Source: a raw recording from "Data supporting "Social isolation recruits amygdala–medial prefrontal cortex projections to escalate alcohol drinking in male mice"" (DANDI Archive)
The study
The authors ask how social isolation and the pathway from the basolateral amygdala to the medial prefrontal cortex affect alcohol drinking and neural responses to alcohol and social contact in male mice.

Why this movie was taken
It is one of many resident-intruder recordings, made before or after 14 days of isolation, with or without stimulation. Here male C57BL/6J mouse M2-2, not yet isolated, moves freely in its home cage with an unfamiliar juvenile, added roughly 30 s before the clip and present throughout. Amygdala axon terminals expressing Chrimson are stimulated with 20 Hz red light; the clip lies within the 5-minute stimulation period. Prelimbic neurons express GCaMP7f (brighter when a neuron is active), imaged by one-photon miniscope through a GRIN lens. Left: background-filtered fluorescence. Right: each pixel minus its 25th percentile in this clip, a difference and not dF/F. 200 frames, 0.3 s apart, each averaging 3 raw frames, cover 59.7 s of a longer session. No motion or bleaching correction was applied by the preparers; contrast is fixed. Scale, times of social contacts and an unstimulated period are not in the clip; orientation may be rotated or mirrored.

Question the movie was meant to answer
How does activity of prelimbic neurons vary during a juvenile encounter with amygdala terminal stimulation before isolation?

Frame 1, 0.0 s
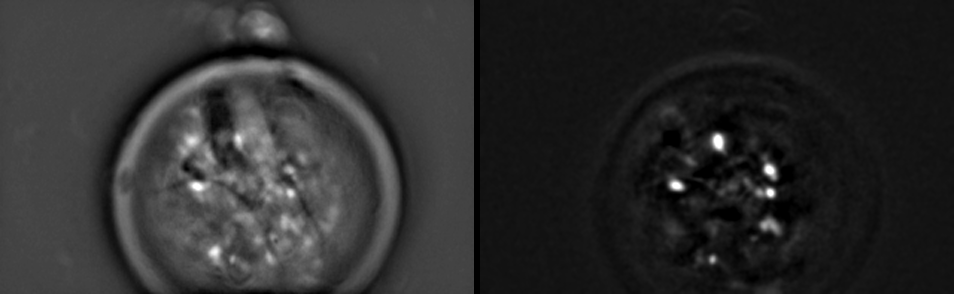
The movie films prelimbic neurons in the medial prefrontal cortex of a freely moving mouse meeting an unfamiliar juvenile. When these neurons spike, calcium enters through voltage-gated channels and GCaMP7f brightens, then dims as calcium is cleared, so the signal reports bursts better than single spikes. In fly visual neurons GCaMP7f loses half its signal in about 0.3 s (PMC10060165); a large calcium load or strong expression could slow this. Amygdala axons release glutamate here. In slices, 20 Hz trains in amygdala axons directly excite prelimbic pyramidal cells and evoke feed-forward inhibition that could prevent firing (PMC9803354), so driving their Chrimson-bearing terminals at 20 Hz could raise activity in some cells and suppress it in others. The clip probes how the local population behaves under this input during social contact, before isolation.

At the start, activity is sparse. Four compact, soma-sized sources stand well above their own low level for the clip, two of them close neighbours, while a dimmer paired source, probably two adjoining or overlapping cells, and a small one are moderately raised. Most of the remaining tissue under the lens stays near its low level, so terminal stimulation is not holding the whole visible population in strong activity at once. Dark branching bands are probably blood vessels absorbing light. Stimulation and the juvenile are both already present, so neither can be credited with these particular events.

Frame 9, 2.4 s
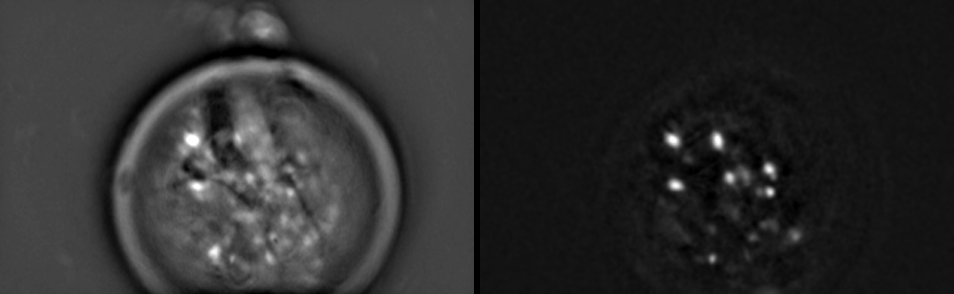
The active set is changing cell by cell rather than as a block. One neuron near the lens edge, which began below its usual low level, returns to that level by about 1.5 s and then brightens steeply by 2.4 s, as expected when a burst of spikes loads a soma with calcium. Whether release from inhibition or new excitation triggered it cannot be told here. Two adjoining central sources climb more slowly from about 0.9 s, probably through accumulating spikes, while the dimmer paired source fades as its calcium clears.

The four initially bright cells are still raised, with the two neighbours and the cell across the field dimming gradually. Lasting over 2 s, these signals suggest continued firing or slow clearance after a large calcium load. Because the 20 Hz drive spans the clip, such staggered, opposing changes suggest that each cell's other inputs and local inhibition also shape its activity; a contribution from juvenile contact cannot be tested here.

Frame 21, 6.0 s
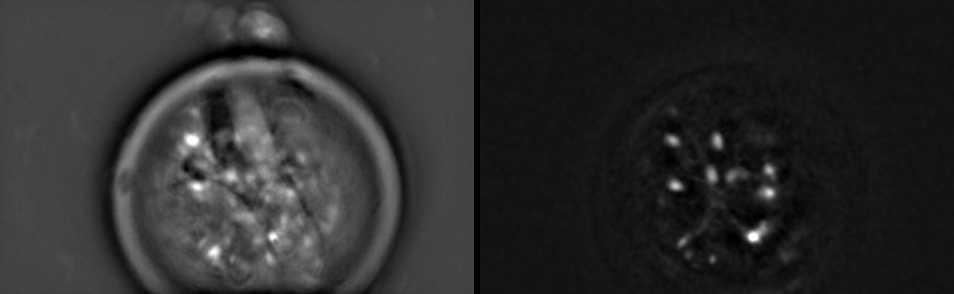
Activity passes to a partly different set of prelimbic neurons. Two adjoining sources, faint at 2.4 s, brighten together from about 4.8 s, and by 6.0 s one is the strongest in the field, suggesting a renewed burst. Their joint rise could reflect shared input or overlapping light. A central neuron also emerges at about 4.8 to 5.4 s and is clear by 6.0 s.

Meanwhile, three strongly active cells at the opposite side fade over seconds, and the paired central sources rise, then fall. One of the fading cells, bright since the start, needs about 4.5 s to lose half its signal. Waning firing could produce this, and so could slow calcium clearance after a large load; the smooth shape does not separate them. One of the two neighbours stays bright while the other dims, so even adjacent cells differ under constant 20 Hz drive.

Thin branching lines appear at 4.8 s, when the tissue is slightly displaced, so some are probably edges of dark vessels. A curved line from the central cell toward a small source below persists at 6.0 s with the tissue back in place, so that one is more likely a dendrite filling with calcium.

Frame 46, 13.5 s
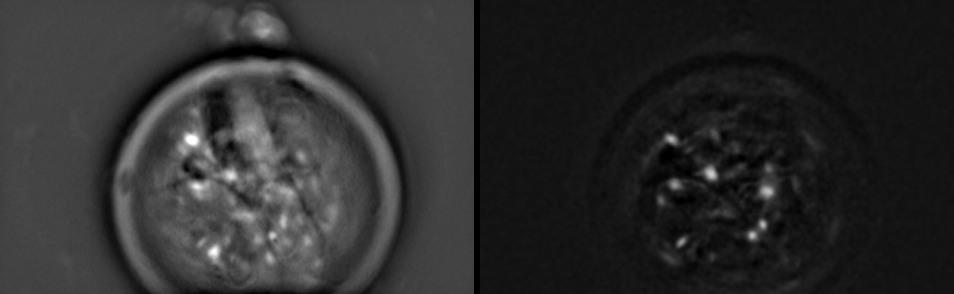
Activity keeps rotating among prelimbic neurons under constant 20 Hz drive. The central cell brightens for over 4 s to a peak at about 8.4 to 9.6 s, then dims slowly, which fits repeated firing during the climb followed by calcium clearance. The curved thin process beside it and the small elongated source at its far end belong to the same episode: soma and far source follow nearly identical courses, both peaking near 9 s, and the process is brightest at 8.4 s with the tissue in place. This favours a calcium-filled dendrite, with the far source probably part of the same cell. The process has faded by about 12 s while the soma is still bright, as expected if calcium clears faster from a thin branch. Streaks at 11.1 and 13.5 s, appearing with a lens-rim outline, are better explained by movement.

Both cells of the bright pair peak near 7 s and decline. The smaller one then rises again from about 11 s and is raised at 13.5 s while the larger keeps falling, so overlapping light alone cannot explain their signals. The far-side cell that burst at 2.4 s fires again and peaks near 11 s, and two fainter sources emerge around 8.4 to 9.6 s, then weaken. Such staggered timing probably reflects differing recurrent input and inhibition.

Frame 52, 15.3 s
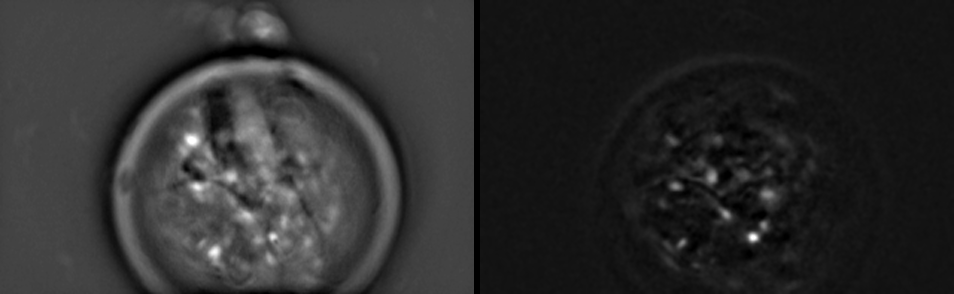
Firing is shifting again, now with a clear split between two closely spaced neurons. One soma dims slightly, then brightens steeply between 14.7 and 15.3 s to become the strongest in the field, probably through a new burst, while its neighbour has been fading since 13.5 s as its calcium clears. Their opposite courses point to separate spike output under the same 20 Hz drive, though not to whether local inhibition causes the split.

A small elongated central source also rises, from about 14.1 to 15.0 s, before the strongest movement, so calcium entry is likely. A broad, dim source nearby peaks near 14.7 s and may be a deeper, out-of-focus neuron. Meanwhile, two strong cells higher in the field gradually dim, through reduced firing or slow clearance.

The thin line reaching the elongated source runs beside a dark vessel and gains a dark parallel edge at 15.3 s as the tissue shifts, so it is probably a displaced vessel edge. It follows a different path from the process that joined the central cell near 8.4 s.

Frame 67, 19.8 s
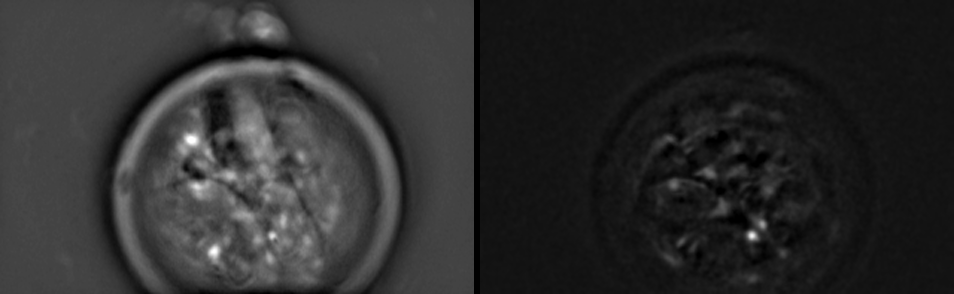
The prelimbic population settles toward a quieter state while one neuron fires a second burst. The soma that burst near 15.3 s loses about a quarter of its signal by 17.1 s, then steps back to its former level by 17.7 s and stays the strongest in the field through 19.8 s. A second step, rather than the length of the signal alone, shows that it fired again. Its close neighbour, dimming until about 17 s, rises in the same step, and a faint source touching the pair rises with them. Shared input or spilled light could link the three. The pair's opposite courses have given way to a joint rise, which argues against fixed mutual suppression.

The small elongated source peaks near 16.2 s and fades clearly by 18.3 s, while a central soma and a broader source across from it dim more gradually, through waning firing or slow clearance. Constant 20 Hz drive evidently does not hold these cells at their earlier levels, though adaptation, inhibition and changing inputs cannot be separated.

The thin curved lines near the vessel nearly vanish at 16.2 and 18.3 s, when the tissue is in place, and return as it shifts by 19.8 s, so they are vessel edges.

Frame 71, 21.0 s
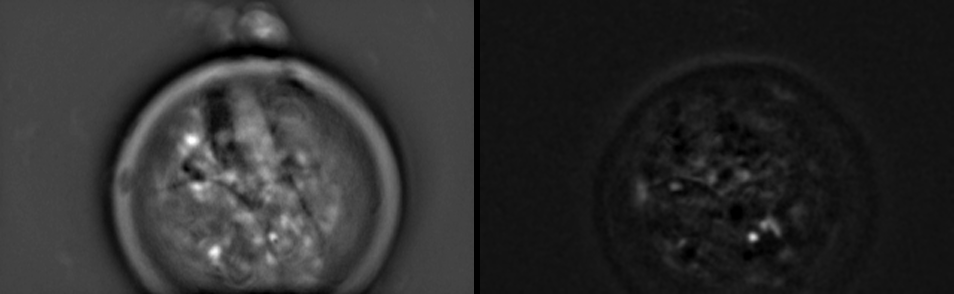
The bright pair keeps its calcium signal while a few other prelimbic neurons add weak activity. The stronger soma holds nearly steady throughout, and its neighbour stays raised, so some continued firing is likely, though slow clearance adds to the tail. When movement streaks clear at 20.7 s, compact sources remain, including a small one beside the curved line and a central one; these are more likely active somata.

A diffuse source near the lens edge emerges at 20.4 s and strengthens by 21.0 s, probably a deeper or out-of-focus neuron beginning to fire. Beside the pair, a hooked source appears abruptly at 21.0 s. Movement returns in that frame, but the source has the place and outline of the dim paired source seen at 0 s, so the same cell or cells have probably fired again. A soma-sized patch next to the pair falls below its usual low level even at 20.7 s, perhaps a cell firing less; inhibition is not shown.

The curved line vanishes, then returns dark where it had been bright, as the edge of a displaced vessel would.

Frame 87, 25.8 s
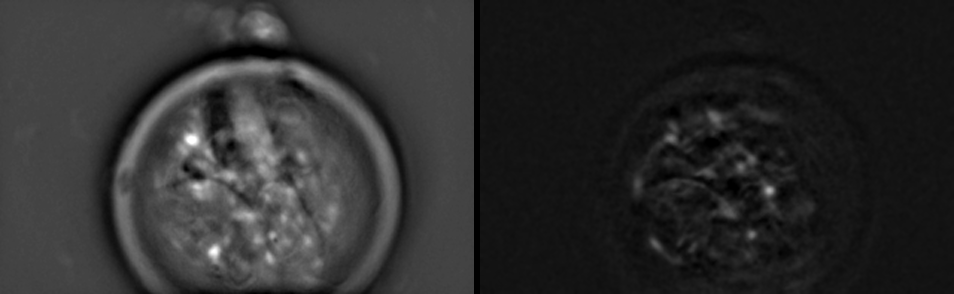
Activity hands over again, from the long-active pair to other prelimbic neurons. The soma that had stayed strongest since 15.3 s dims steadily and is only weakly raised by 25.8 s. Its decline is fairly smooth, so calcium clearance with little further firing could account for it. The hooked signal beside it persists through 22.5 s, then fades by about 24.3 s, so the movement considered at 21.0 s is unlikely to be its only cause. The lens-edge source brightens until roughly 21.9 to 22.5 s, then declines.

A central soma-sized patch, below its low level at 21.0 s, brightens abruptly at about 22.8 to 23.4 s and forms a compact source at 24.3 to 24.9 s, consistent with a cell moving from low firing to a burst. It dims by 25.8 s, although movement also smears it. One of the two neighbouring cells that were bright at the start then fires again: it emerges from about 24.6 s and is the strongest source by 25.8 s. This turnover, with earlier cells returning under unchanged 20 Hz drive, suggests that local circuitry and other inputs help determine which cells fire.

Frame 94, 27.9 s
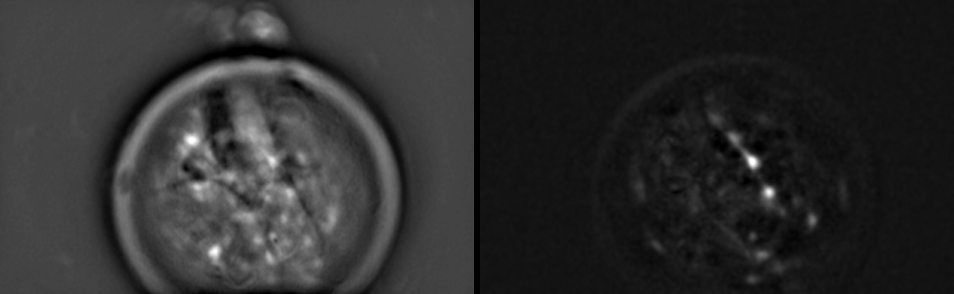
One prelimbic neuron is building a large calcium load while its neighbour, strongest at 25.8 s, remains active. The new soma brightens steadily from 26.1 s and leads the field by 27.0 s. A climb lasting nearly 2 s fits repeated spiking better than one burst. A tapered process joined to it brightens too, after the movement streaks have cleared by 26.4 s, so this is better evidence for a calcium-filled dendrite than the earlier lines, although a vessel edge could still contribute. The source at its far end fades meanwhile, so it is probably another cell. A swelling along the process, distinct by 27.6 s, could be dendritic or an overlapping soma.

The round neighbour dims slightly, then strengthens again by 27.9 s, probably with renewed firing. A small source below it fades, while two fainter ones farther out emerge around 27.0 s and persist. Activity is therefore concentrating in a few cells under unchanged 20 Hz drive, perhaps through shared input, which timing alone cannot establish.

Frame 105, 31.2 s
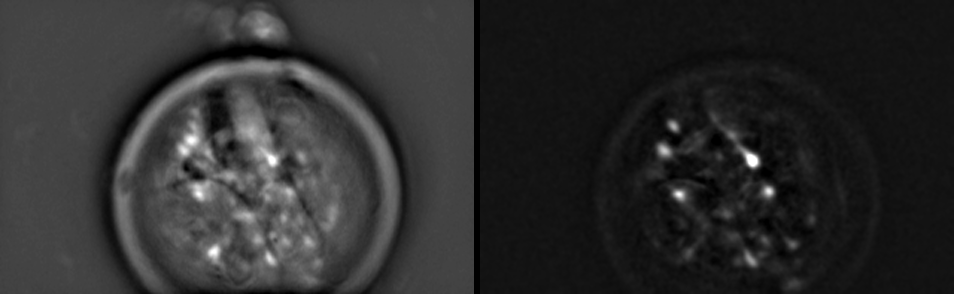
The prelimbic population broadens from a few strongly active cells to a more distributed set. Three somata across the field are recruited almost together: two emerge faintly at 30.0 s and a third by 30.6 s, and all climb through 31.2 s. This fits accumulating spikes, perhaps from shared input, though calcium timing cannot show a connection. Movement edges appear beside the third soma, but a shift alone poorly explains three compact sources brightening progressively. Smaller sources lower in the field also strengthen around 30.0 to 30.6 s, while one that rose near 29.1 s weakens.

The soma with the tapered process strengthens further and stays strongest, so its repeated firing probably continues. Its round neighbour peaks around 28.5 to 29.4 s, then dims as firing probably wanes. The swelling along the process fades after about 29.4 s while the soma stays bright, favouring a separate overlapping cell over a dendritic swelling. Recruitment this late under unchanged 20 Hz drive again points to additional inputs or changing circuit state.

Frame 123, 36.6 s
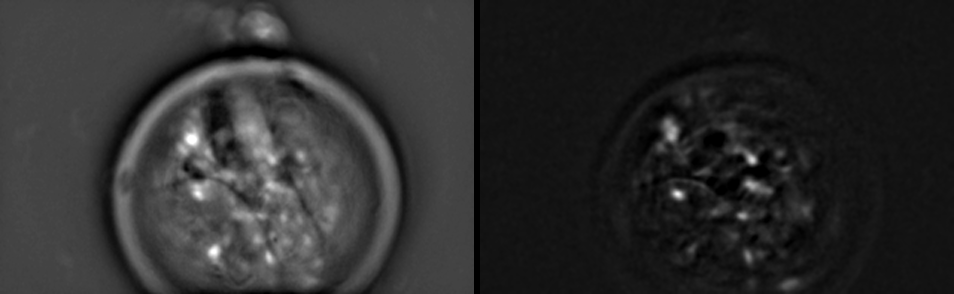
The broader recruitment breaks up as the newly active prelimbic neurons follow separate courses. Of the three recruited somata, the one beside the curved line peaks near 32.4 s, then declines slowly and smoothly while staying raised, through continued firing or slow clearance. One of the other two fades by 34.8 s, while a source between them appears at 32.1 s and outlasts it, so their near-simultaneous onset did not become lasting shared activity. That source lies where a neuron burst at 2.4 s. A smaller cell farther across has a brief bout near 33.6 s.

The soma with the tapered process stays strong to about 33 s, then dims, clearly by 35.7 s, as its long firing episode probably wanes. Its far process has mostly faded by 34.8 s while the soma is still bright. Faster calcium clearance from a thin dendrite could explain this, though a vessel edge remains possible. The round neighbour keeps dimming.

A new neuron beside that neighbour begins to brighten by 35.1 s, before the dark edges return, and peaks at about 36.3 s, so this is a real burst. Its signal merges with the fading neighbour into an elongated patch that movement exaggerates. A small source below it also steps up twice, near 35 and 36.5 s.

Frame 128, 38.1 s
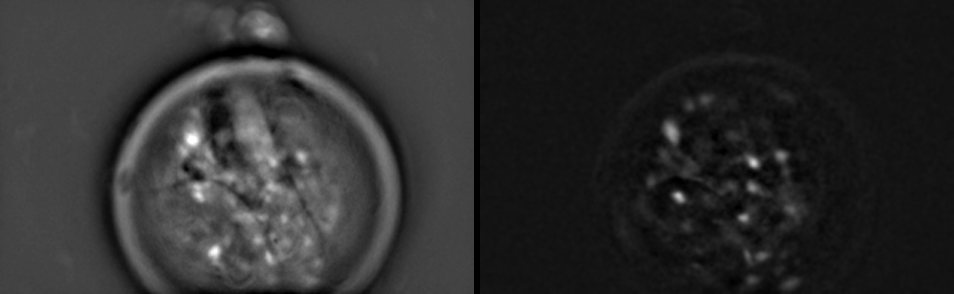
Several prelimbic neurons keep a calcium signal while others add new bursts. The soma beside the curved line, a larger source higher up and the soma with the tapered process remain bright after most movement edges clear by 37.5 s, so movement alone cannot explain their signals. Their courses differ: the first loses about a quarter of its signal between 36.6 and 38.1 s, the tapered soma holds nearly level, and part of the larger source brightens to about 36.9 s, then dims, as after a short burst. A neuron across from the tapered soma is faint at 37.2 s, then brightens stepwise to a distinct peak by 38.1 s, its second bout after one near 33.6 s and consistent with accumulating spikes.

The elongated central patch resolves into a compact source with a dim tail, then fades as calcium from its burst clears. The dark patches around it largely disappear with the edges, so they are poor evidence for inhibited cells. The curved line again turns from bright to dark while its neighbouring soma stays bright, favouring a displaced vessel edge. Activity remains selective under the unchanged 20 Hz drive.

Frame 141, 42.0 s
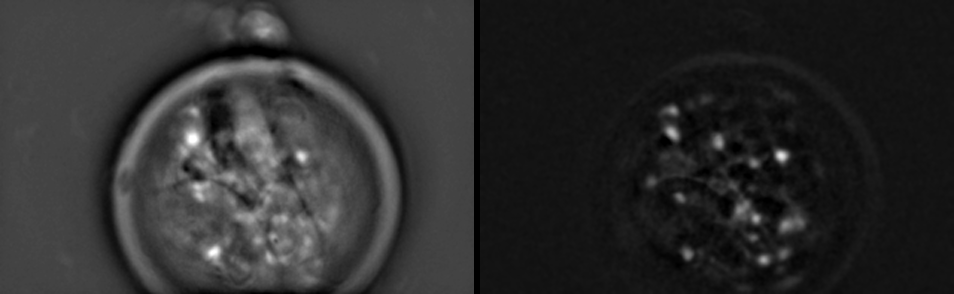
Prelimbic activity is being handed on again, and it broadens: by 42.0 s about a dozen sources are clearly raised at once, the most so far. The soma beside the curved line and the tapered soma dim, through waning firing and calcium clearance. A cell close to the tapered soma nearly loses its signal by 40.2 s, returns at 40.8 s and is the strongest in the field by 42.0 s. Its earlier calcium had largely cleared, so this rise points to a separate bout of spiking.

The large source toward the lens edge strengthens to about 39.3 to 40.2 s as the neuron that burst at 2.4 s and near 11 s fires again, then dims as a small neighbour brightens. Another soma emerges at 40.8 s and climbs through 42.0 s, fitting accumulating spikes; its place and oval shape match one of the four cells bright at 0 s, quiet in between. A broad, two-part source on the far side builds from about 39.3 s, possibly overlapping or out-of-focus cells.

The patchy central cluster grows among new dark gaps and fine lines, so movement may add to it, although a compact source within it persists from 40.2 s. Under constant 20 Hz drive, neurons can evidently fall quiet and re-engage within seconds or after half a minute.

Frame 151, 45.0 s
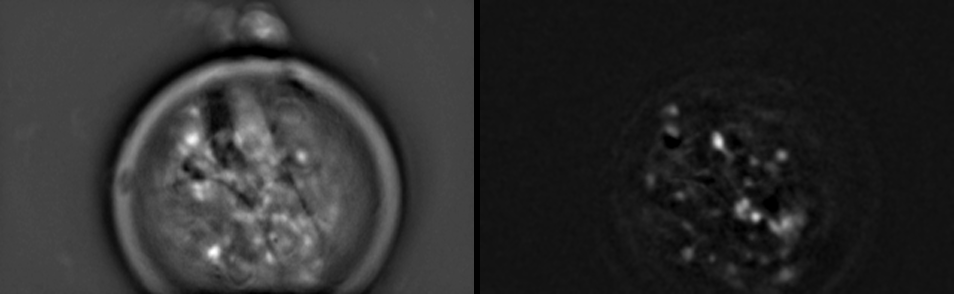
Prelimbic activity shifts toward an oval soma and a cluster across the field from it, while the neuron strongest at 42.0 s winds down. That neuron dims mainly by 42.9 s and then levels off still raised, fitting a finished burst with some continued firing or slow clearance. The oval soma brightens by 42.6 s, dips, and rises again at 45.0 s, so it fires in repeated bursts. Lower sources near the lens edge fade, while another near the lower edge begins to rise from about 44.1 s.

In the cluster, one compact cell climbs to about 44.1 s, then dims slightly as adjoining sources brighten at 45.0 s, so these neighbours probably spike separately. The broad two-part source strengthens from 43.5 s and gains an arm toward that cell. Overlapping cells or a dendrite could produce this, though shifting dark edges may shape it.

A fine line reaching the cluster, clearest at 44.1 to 44.4 s, could be a dendrite or a vessel edge. The dark patch deepening beside one soma is the neuron that was strong near 39.6 s, whose signal has been falling smoothly as calcium clears. It now drops below its own low reference, which is set high in a cell active this often, so the darkness marks a quiet cell and not inhibition.

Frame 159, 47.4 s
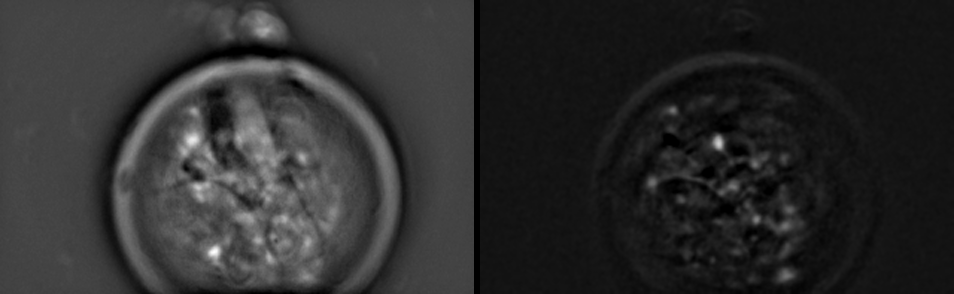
Prelimbic activity contracts as the cluster winds down, while the oval soma holds its calcium signal. The cluster is still strong at 45.3 s and clearly dimmer by 45.9 s, before the strong movement edges return at 46.2 s, so its cells probably fire less as calcium is cleared. Its compact member outlasts the adjoining sources, again suggesting separate spiking. The broad two-part source also weakens. The oval soma dims only slightly by 47.4 s, more than 4 s after brightening, which fits repeated bursts.

A neuron near the lower lens edge runs against this decline, brightening by 45.9 to 46.2 s and staying raised, while a fainter source emerges at 45.9 s and fades by 47.1 s. Constant 20 Hz drive thus still accompanies opposing changes.

The short taper on the oval soma is visible before the movement and may be a proximal dendrite, but its longer extension appears only with the edges. The dark patch beside the cluster nearly clears at 45.9 s and then returns with them, so inhibition remains unsupported there.

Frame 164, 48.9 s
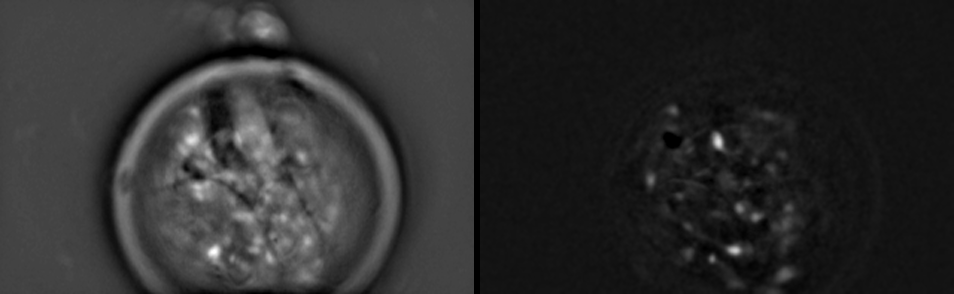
A lower, elongated prelimbic soma that fired weakly at 45.9 s now fires again, more strongly, beside the persistent oval soma, while the remaining cluster activity fades. It is barely raised at 47.4 s, becomes distinct by 48.0 s and climbs to a peak at 48.9 s, fitting accumulating spikes. A thin process reaching back from it emerges at 48.6 to 48.9 s, when most movement edges have cleared, so a calcium-filled dendrite is plausible, though a vessel edge remains possible.

Farther up, a second soma appears at 48.3 to 48.6 s beside a compact neighbour that dims slightly by 48.9 s, while the central source fades. The oval soma brightens again after a slight dip, probably through renewed firing.

A soma-sized dark patch persists as movement clears and overlies a bright cell in the fluorescence view. This is the neuron that was strong near 39.6 s, and its fluorescence is still sliding toward the level it had at 0 s. The simplest reading is a cell gone quiet between bouts as its calcium clears; neither synaptic inhibition nor loss of excitation can be singled out under the constant 20 Hz drive.

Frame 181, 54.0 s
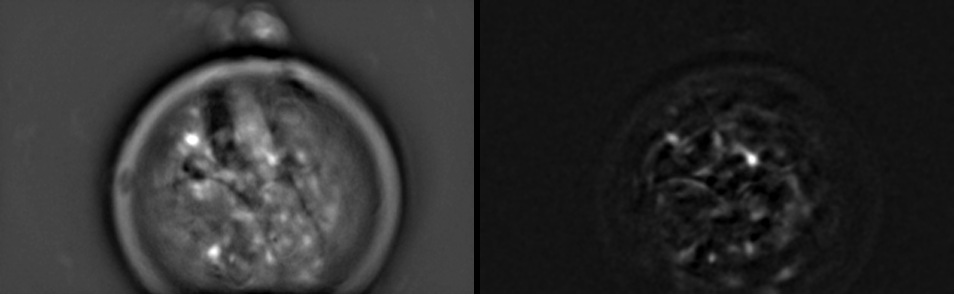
A prelimbic neuron that had gone quiet fires again. Its fluorescence slides to about the floor it showed at 0 s, turns near 50.4 s and rises steeply from 51.0 s; the soma is raised by 51.6 s and among the brightest sources at 52.2 s, while movement edges are faint. The dark patch therefore marked rest between bouts, not a fall below it. The rise fits a new burst from returning excitation; rebound after inhibition is possible but not needed under the constant 20 Hz drive.

The oval soma stays strong to about 50.7 s, then dims steadily as its long firing bout probably wanes. The lower elongated soma fades sooner, already by 49.8 s, and its thin process disappears with it, as a dendrite would, although movement changes there too.

The tapered soma that led near 31 s also returns: faint at 51.6 s, it climbs to become the strongest by 54.0 s, fitting accumulating spikes. It has the same position and the same taper in the same direction as before, which favours a proximal dendrite, although the longer extension appears only as movement edges return at 53.1 s.

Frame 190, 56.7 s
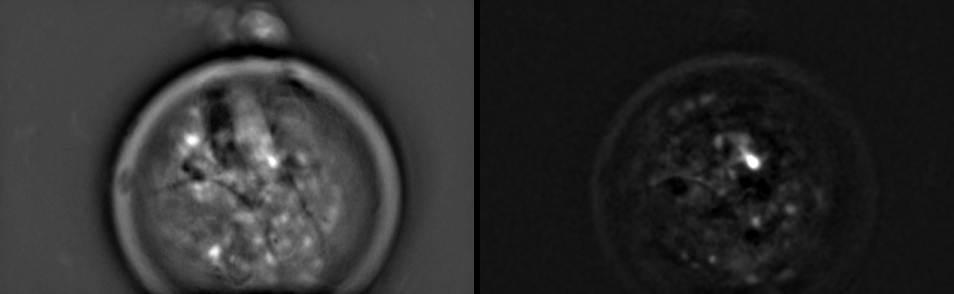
The tapered prelimbic soma keeps accumulating calcium while most other activity stays weak. It brightens and broadens until about 55.8 s, then holds near that level through 56.7 s, so repeated firing is more likely than one burst. Its taper stays joined and bright after most movement edges clear at 55.2 s and repeats the shape it had in the cell's earlier bout, strengthening the proximal-dendrite reading, though the fainter line beyond it remains uncertain.

A cell farther up fades by about 56.4 s as firing wanes and calcium clears, while two small sources on the opposite side become distinct by 55.8 s and persist, fitting modest new activity. Activity is thus concentrating in one cell under the unchanged 20 Hz drive.

A diffuse arc beside the bright soma at 56.7 s could be a neighbouring cell, but the curved line and lens rim return then. Dark tissue beneath the soma deepens as it brightens, which background filtering could produce, so it does not establish inhibition.

